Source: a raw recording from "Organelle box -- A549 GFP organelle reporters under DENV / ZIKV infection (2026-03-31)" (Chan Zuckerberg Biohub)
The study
Live human lung adenocarcinoma A549 cells, each well carrying one GFP-tagged organelle marker, were imaged in 3D every 6 h on a spinning-disk confocal as two uninfected replicate wells, a dengue-infected well and a Zika-infected well. With this marker there are 9 dengue fields (C1), 9 Zika fields (D1) and 18 uninfected fields (A1, B1).

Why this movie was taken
It is one field of the dengue well C1, part of a systematic collection and not chosen for what it shows. Left panel: GFP-tagged SEC61B, marking endoplasmic reticulum, as a maximum projection that may not span the whole cell depth (gamma 0.7, fixed contrast, brightest parts may saturate). Right panel: label-free phase of the same field, one plane, reconstructed from brightfield. Scale 0.352 µm per pixel. Only 4 frames, at 0, 6, 12 and 18 h after the first; filming began a few hours after virus was added, exact delay and dose not given. No channel reports which cells are infected. Cells can move, divide or detach unseen between frames. Bleaching, drift and focus are uncorrected. Fields of one well may overlap and are not independent replicates.

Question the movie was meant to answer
Does the distribution or brightness of the endoplasmic reticulum marker, or the shape and number of cells, change over 18 h in a dengue-exposed well, and does any change differ from uninfected wells?

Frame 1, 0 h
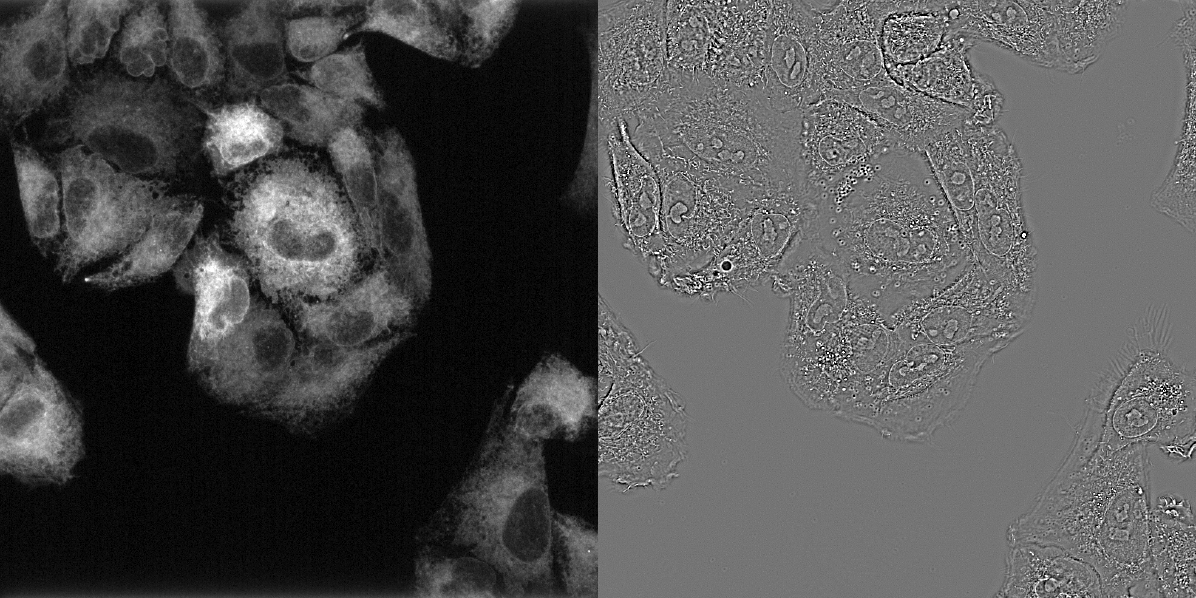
These A549 cells, lung epithelial tumour cells, carry GFP on SEC61B, a subunit of the Sec61 channel through which ribosomes thread new secretory and membrane proteins into the endoplasmic reticulum. The marker follows the ER as one continuous membrane, from the nuclear envelope through dense perinuclear sheets to peripheral tubules. Dengue depends on this organelle: in other work, its polyprotein is made at ER membranes, its RNA is copied in invaginations of them, and virions bud into the lumen. The movie tests whether that use visibly reorganises the ER or harms cells.

At this point the cells are spread and attached in islands with free edges, and phase shows intact nuclei with clear nucleoli. The ER looks largely ordinary, with marker outlining nuclei, filling the perinuclear cytoplasm and thinning into a lacy network at cell margins. One cell bears fine fibres at its free edge, probably retraction fibres or filopodia.

Marker level differs greatly between neighbours: a compact cell, a large cell with a lobed or double nucleus, and a cell with an indented nucleus are brightest. Unequal transgene expression or cell thickness could explain this as readily as early infection, so brightness alone identifies no infected cell. No widespread rounding or loss is evident, giving a baseline for each cell.

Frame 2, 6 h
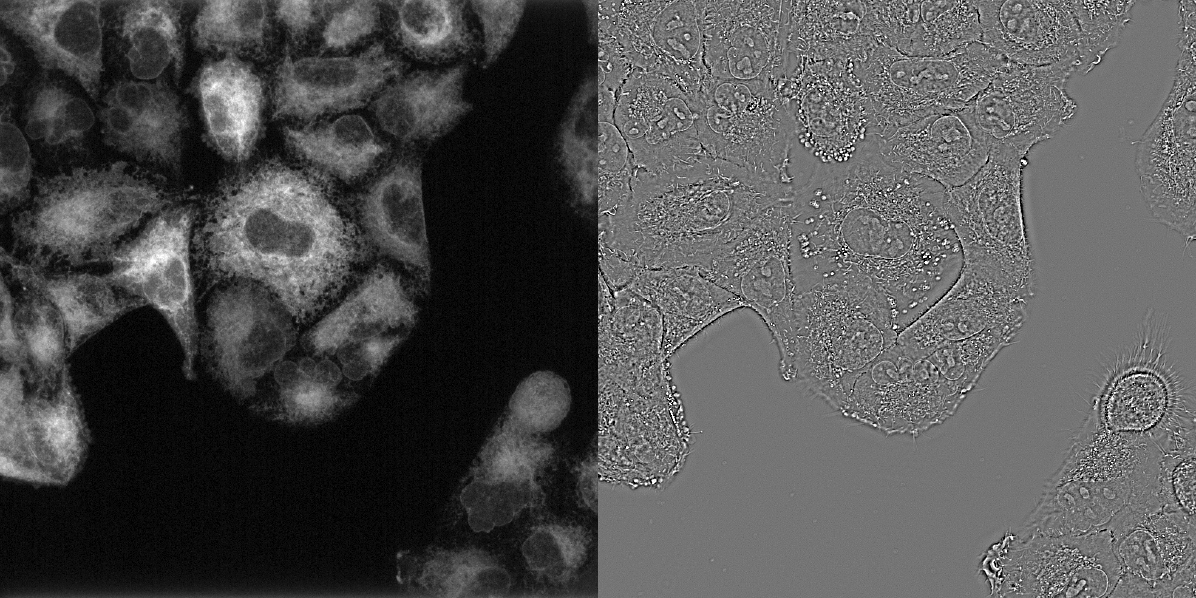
Over these 6 h the cells mainly crawled, spread and re-packed, and the ER followed their shapes. The left-hand and central islands have joined, probably through the bright cell with the indented nucleus, now stretched with a trailing process. Smooth concave free edges suggest contractile actin tension between anchored points, as in other epithelial cells. The large central cell keeps a dense perinuclear ER and lacy rim. Its refractile granules, perhaps lipid droplets or endosomes, look more prominent, but many were already there as out-of-focus rings at 0 h, so a real increase is uncertain.

The fibre-bearing cell has rounded while its fibres stay attached, which favours retraction fibres over filopodia. Its marker fills the sphere without a clear nuclear outline. An uninfected cell caught in metaphase shows the ER excluded from a dark central zone, which this cell lacks, so metaphase is not supported; another mitotic stage or early detachment remains possible.

Multilobed nuclei are easy to find here, but at least two cells of the upper island already had them at 0 h and uninfected fields contain many, so they are probably a trait of these A549 cells. A few cells begin to show a brighter ER patch beside the nucleus, no more than in uninfected fields at this time. Neither ER clustering nor cell loss yet points to dengue, and the spreading layer argues against general toxicity so far.

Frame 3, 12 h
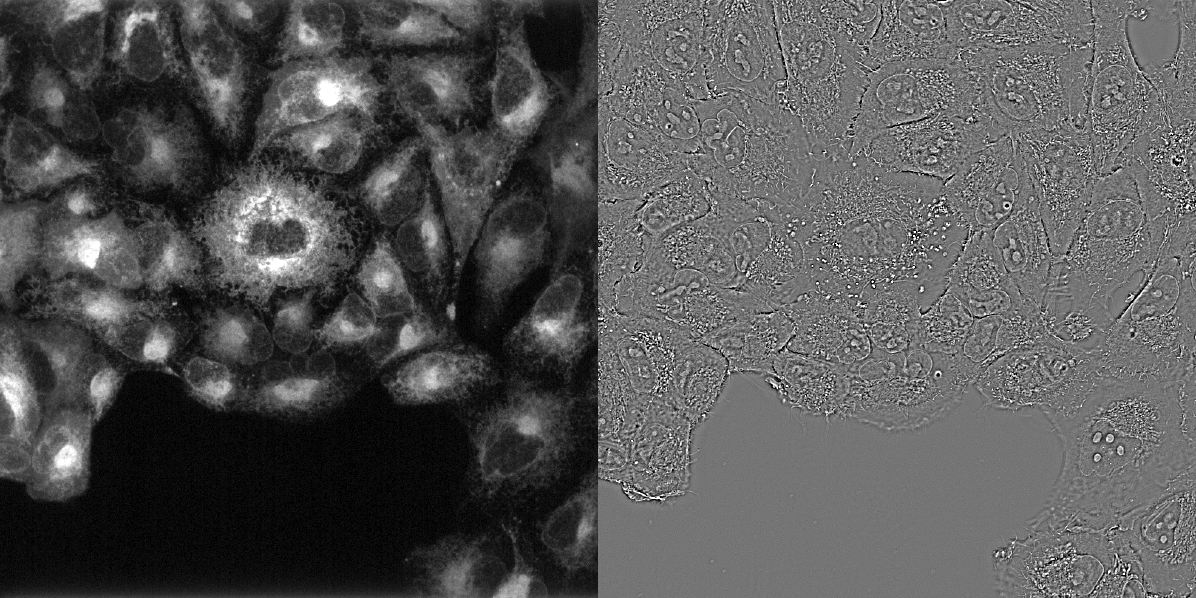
The ER has reorganised in many cells at once: marker that was spread through the perinuclear cytoplasm at 6 h now gathers into a compact mass on one side of the nucleus, often in a nuclear indentation, while the nuclear envelope and peripheral network remain visible. Compact regions at least 2.5 times brighter than their surroundings rise from 5 to about 35, typically 30 µm² in their brightest core. Three uninfected fields at this time hold only 0 to 4, including one just as densely covered by cells, so crowding alone is an unlikely cause. A second dengue field and a Zika field each hold 26. The change therefore goes with the infected wells, and it fits other work in which flaviviruses including dengue concentrate ER into large perinuclear replication compartments (PMC10754076). No signal here shows virus in any one cell, and normal clustering around the centrosome may set where the mass forms.

The large central cell responds differently, with coarse, clumped ER ringing its nucleus, dark gaps within it and a lacy rim. Its refractile granules persist, so some gaps may be displaced ER.

Cells also advanced and joined the islands across much of the free space, raising cover from about two thirds to four fifths of the field, with no widespread loss. The rounded cell is no longer identifiable; division, respreading or detachment could explain that.

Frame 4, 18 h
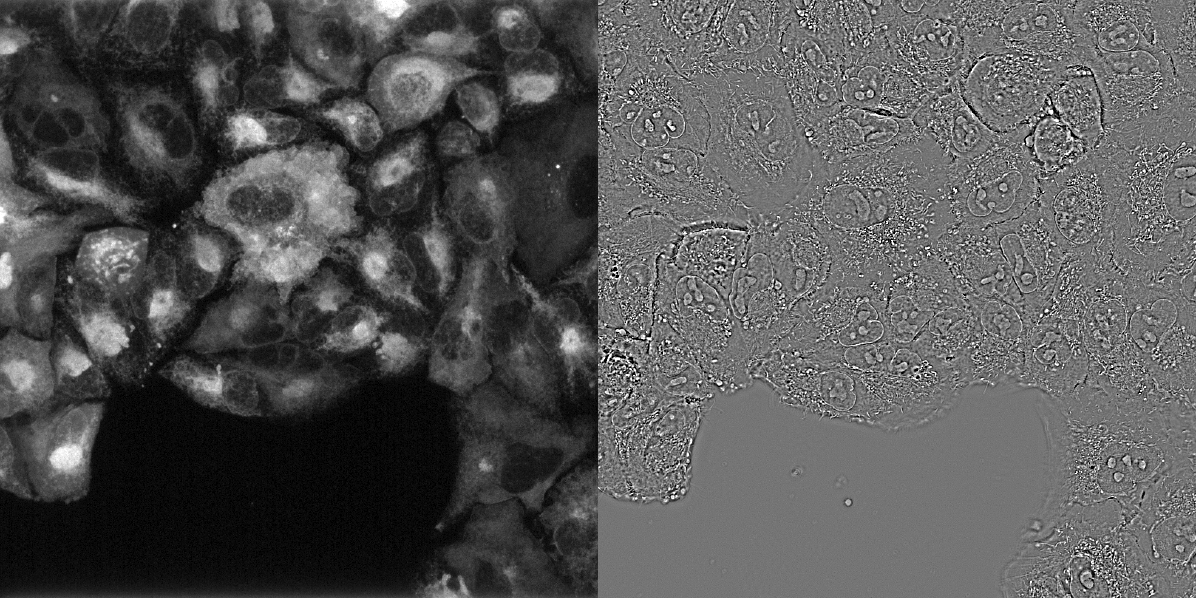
The juxtanuclear ER masses persist in many cells, with about 32 compact bright regions now against 35 at 12 h, so this organisation is not a passing fluctuation. Uninfected fields at this time hold only 1 to 8, even where their cells are more crowded, while a second dengue field holds 35 and a Zika field 27. More masses than before have a dim centre within a bright rim, which would fit ER packed around the centrosome and Golgi, or around viral replication membranes; SEC61B alone cannot separate these. The marker averaged over all cell area has not risen, so the ER signal has been redistributed more than increased.

The large central cell, if correctly followed by its two-lobed nucleus, size and position, has changed most. Its coarse perinuclear clumps and lacy rim have given way to a more even, fine-textured ER reaching a lobed margin, with fewer prominent refractile granules in phase. Thickening could blur tubules in projection, and focus could dim the granules, so ER remodelling is not certain.

A few cells look stressed or are rounding: one on the left has a sharp refractile border and coarse bright ER patches, and a small granular cell at upper right is rounded beside two neighbours that have also drawn up. Early death, or mitosis for the rounded cell, is possible, and occasional rounding occurs in uninfected wells too.

Neighbours closed the small gap at upper right, while the large gap has stopped shrinking, at about 8,600 µm². There is no widespread cell loss, so the ER changes well before the layer is visibly damaged.

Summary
SEC61B sits in the ER membrane, where secretory and membrane proteins are made and where, in other work, dengue translates its polyprotein, copies its RNA and buds. At 0 h these A549 cells formed spread islands with ordinary ER: nuclear envelope, dense perinuclear membrane and lacy periphery. By 6 h the cells had crawled and re-packed, joining two islands, and the ER mostly followed their shapes; one cell had rounded on its attached fibres. By 12 h many cells held a compact ER mass on one side of the nucleus, while the envelope and peripheral network remained, and cells had closed much of the free space. At 18 h the masses persisted, more of them with a dim centre, and the large gap had stopped shrinking. A large central cell, probably the same one throughout, went from lacy ER at 0 and 6 h to coarse perinuclear clumps at 12 h, then to a finer, more even texture at 18 h. A few cells rounded or looked stressed, but the layer survived.

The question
Yes for ER distribution, with limits. Compact bright ER regions numbered 2, 5, 35 and 32 at 0, 6, 12 and 18 h. Three fields from the two uninfected wells never exceeded 4 up to 12 h or 8 at 18 h, although one was as densely covered at 12 h and denser at 18 h. A second dengue field rose to 35 and a Zika field to 27. Crowding alone is therefore an unlikely cause, and infection is the likeliest one. It also fits other work: flaviviruses including dengue concentrate ER into perinuclear replication compartments (PMC10754076), and perinuclear ER signal rises in dengue-infected but not in mock U2OS cells (PMC9640912). Only one well per virus was compared, its fields are not independent, and no reporter marks infected cells.

Total brightness did not clearly change: the average over cell area fell by about a tenth, within the fall of 2 to 14% in uninfected fields, so ER was redistributed more than gained; a few masses saturate. Cell cover rose from about 60 to 80% of the field, as it also rose in uninfected wells, through migration, division or both. No widespread death appeared, so no dengue effect on cell survival is shown in this period.

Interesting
1. ER gathers beside the nucleus between 6 and 12 h, often in an indentation and sometimes around a dim centre, in dengue and Zika fields but hardly in uninfected ones. It is probably built on viral replication membranes, though it could surround the centrosome and Golgi. Staining for dsRNA, NS3, pericentrin and GM130 would show whether each mass holds virus and where it sits.

2. The large central cell's ER coarsens, then becomes finer and more even, while its refractile granules look prominent at 6 and 12 h and less so by 18 h. This might link ER remodelling to lipid-droplet storage and use, or reflect stress and recovery. Confidence is low: it is one cell, its identity is inferred, and focus may account for part of the granule change. Frequent imaging with a lipid-droplet dye and an ER-stress reporter would test it.

3. Many cells have lobed or multiple nuclei, but several did at 0 h and uninfected wells show the same, so this is probably a trait of the A549 line rather than an effect of dengue. What may be new is an ER mass lodged in the nuclear indentation. A histone reporter with this marker, imaged every few minutes, would show whether the mass deforms the nucleus or fills an existing hollow.

